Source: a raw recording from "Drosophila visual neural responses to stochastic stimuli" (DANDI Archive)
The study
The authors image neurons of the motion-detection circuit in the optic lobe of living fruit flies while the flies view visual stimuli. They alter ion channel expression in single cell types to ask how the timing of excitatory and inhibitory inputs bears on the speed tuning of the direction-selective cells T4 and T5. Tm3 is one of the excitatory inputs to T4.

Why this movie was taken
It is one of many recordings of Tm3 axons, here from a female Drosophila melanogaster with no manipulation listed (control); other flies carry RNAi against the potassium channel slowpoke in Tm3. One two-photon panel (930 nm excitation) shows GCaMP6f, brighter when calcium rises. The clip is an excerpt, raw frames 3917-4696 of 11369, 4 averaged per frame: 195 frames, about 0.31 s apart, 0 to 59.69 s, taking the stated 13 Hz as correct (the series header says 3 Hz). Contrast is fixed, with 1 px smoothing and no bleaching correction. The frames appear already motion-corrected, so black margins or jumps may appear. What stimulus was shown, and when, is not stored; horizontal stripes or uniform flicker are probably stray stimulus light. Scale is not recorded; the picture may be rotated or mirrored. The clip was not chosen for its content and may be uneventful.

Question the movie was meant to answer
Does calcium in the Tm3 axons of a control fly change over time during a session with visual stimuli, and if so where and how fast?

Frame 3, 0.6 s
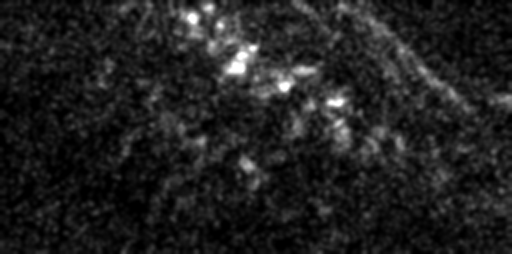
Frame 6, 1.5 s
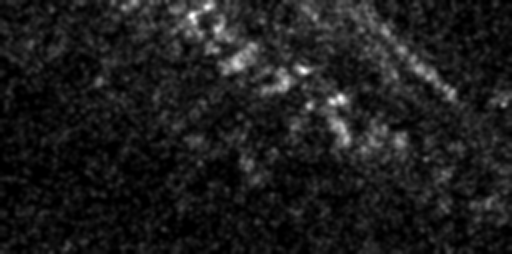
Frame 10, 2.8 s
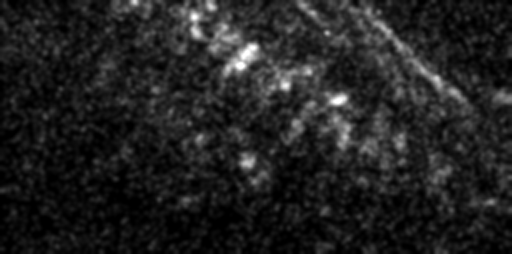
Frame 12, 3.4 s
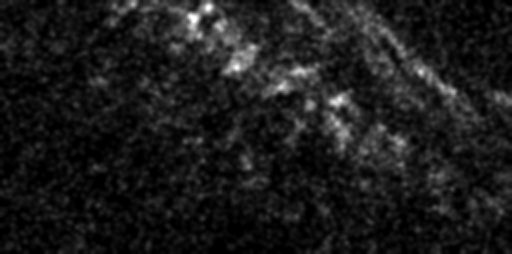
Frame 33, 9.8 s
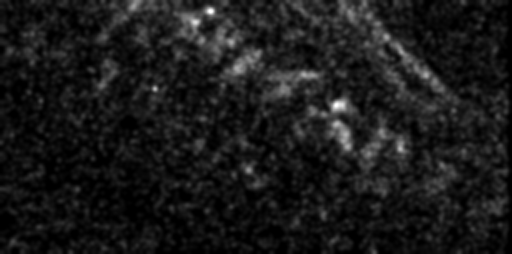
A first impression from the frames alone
Six active phases on a clock-like cycle of about 10 s. Calcium rises at about 0.6, 10.5, 20.9, 30.8, 40.6 and 50.8 s, stays active for 4-5 s, then rests for 5-6 s. A fixed 10.0 s grid starting at 0.6 s fits every onset to within about one averaged frame (0.31 s). That precision suits an externally timed stimulus of about 5 s with a 5 s pause better than an internal or behavioural rhythm. The near-round period also gives weak support to the 13 Hz frame rate, because at the header's 3 Hz the period would be about 43 s. The notes say excerpts from other control flies lack this cycle, so the protocol may differ or change within a session. The cause is inferred, since no stimulus times are stored.

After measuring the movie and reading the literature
Screen timetable probably drives the ten-second cycle
A fly's visual neurons brightened about every ten seconds, probably because the display changed for five seconds and then rested for five: five of six recordings show a ten-second cycle in background light, though two of those five flies' neurons did not clearly follow it.

Two decisive tests could not be run: no stimulus log is stored, and no recording in darkness was available. The cause is therefore inferred, though from several independent measurements.

Tm3 neurons feed brightness signals into the fly's ON motion pathway. In the main movie their terminals become active six times, with half-rise onsets from 0.46 to 50.70 s and a period of 10.05 +/- 0.05 s. Phases last 3.4-4.9 s and rise 31-72%. Onsets stray up to 0.41 s from an exact 10 s grid. All 9 bright regions follow the cycle, and movement does not explain it.

If a display sets this rhythm, its timing should be tied to the recording, not to the animal. I took the phase of the dark-pixel fluctuation in the main movie and tested it in four other control flies, in raw session frames modulo 130 (10.0 s at 13 Hz). It held in 4 of 4 (p 0.0005-0.006), after dropping frames with black margins or large shifts. Across all five controls the onsets are 25, 28, 35, 29 and 23 of 130 (p=0.0003); measured from clip start they scatter (p=0.15). Averaging four raw frames or choosing excerpts would not produce this agreement. A blind period scan finds 130-132 frames in 5 of 6 movies; 15983147 fails it.

The dark-pixel signal is probably screen light. Two controls show it without a calcium cycle, so there it cannot be scattered calcium light. In the main movie, strong dips below rest occur in 7.4% of active frames and none of the resting frames. Against this, average negative deviations follow the cycle in only 1 of 6 movies, and in the three other movies whose calcium also cycles scattered fluorescence could contribute.

Calcium follows the timetable in 3 of 5 controls and in the one slo-RNAi fly, at another phase and session length. The first reader's note that other controls lack the cycle is thus wrong for two of four. In the remaining two, mean calcium is not higher during stimulation, yet fast changes still track the light within active phases; movement, receptive-field position or ongoing activity remain possible reasons.

The source paper could not be read. The nearest paper opened, PMC10522332, describes uniform mean-luminance periods that 'typically lasted 5 s', in a passage leading into behaviour experiments. It agrees with the resting phase inferred here but does not document this experiment. Support for 13 Hz holds only if the cycle was designed as 10 s.

The rhythm is real and the external-stimulus reading is well supported. It reflects the experimental timetable, not new biology; what remains is a way to recover stimulus timing where none is stored.

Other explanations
Internal or behavioural rhythm: about 2%. For: calcium alone in one fly cannot exclude it. Against: 5 of 5 controls share phase in session frames, 3 of 5 in calcium. Optical artefact making the calcium cycle (stray light, motion, focus): about 2%. For: bright/dark correlation r=0.60. Against: bright change about 17 vs dark about 1 grey level; cycle survives subtraction of dark signal; shift r=-0.01; 2 movies have the dark cycle and no calcium cycle. Scattered GCaMP light as the source of the dark-pixel cycle: not excluded in 15983147, 15982805 and 15983372, where calcium also cycles and negative-only deviations are off-cycle (r=-0.18, -0.16, -0.15); unlikely in 15982310 and 15983286 (calcium unlocked) and, from 7.4% vs 0% dips, in the main movie. Different or switching protocol: no evidence among the 5 controls as regards timing; stimulus content may differ. The slo-RNAi movie has another phase (71) and another session length.

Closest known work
PMC10522332 (opened, passages only) is nearest: fly vision with two-photon imaging; a 'DAC lab' heading suggests the same laboratory (inference). Its Methods, in a passage leading into behaviour experiments, say stimuli were preceded and succeeded by uniform stimuli of the same mean luminance that 'typically lasted 5 s'. Same: 5 s uniform interleaves. Differs: gratings, behaviour, and imaging of T4/T5/HS/CH, not Tm3. PMC13211874 (opened, passages): ternary white noise at 20 Hz in one 500 s run for Mi1 and C2/C3; no 5 s cycle in the passages read. PMC8371135 (search result only, not opened). What is left as new: only the recovered timetable for these recordings.

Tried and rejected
My earlier argument that below-rest dark pixels prove screen light in general is narrowed: negative-only deviations follow the fixed phase in only 1 of 6 movies (15982310, p=0.017; 15983286 p=0.10; main p=0.50; other three r<0). Strong dips favour on frames in 6 of 6, but in 15983147 only 1.1% vs 0%. Blind period scan on dark pixels failed in 15983147 (90 frames). Earlier dark-pixel values for 15982310 and 15982805 included frames with black margins (76 and 68 of 195); the cycle remains without them. In 15982805 no truly tissue-free area was available (dark mean 30). Fast calcium vs dark light is strongest at lag 1 in the main movie (r=0.48) but at lag 0 in 15983147 (0.66), and in the slo-RNAi fly lag 0 is 0.24 and lag 1 is -0.12, so no latency is claimed. Row stripes: 2.66 vs 2.34 on/off, not relied on. Weak 13.9 and 13.6 s calcium fits in the two unlocked movies not interpreted. Correlation of dark light between two movies of the same raw frames (r=0.37, lag 2) is post hoc. No genotype claim (n=1).

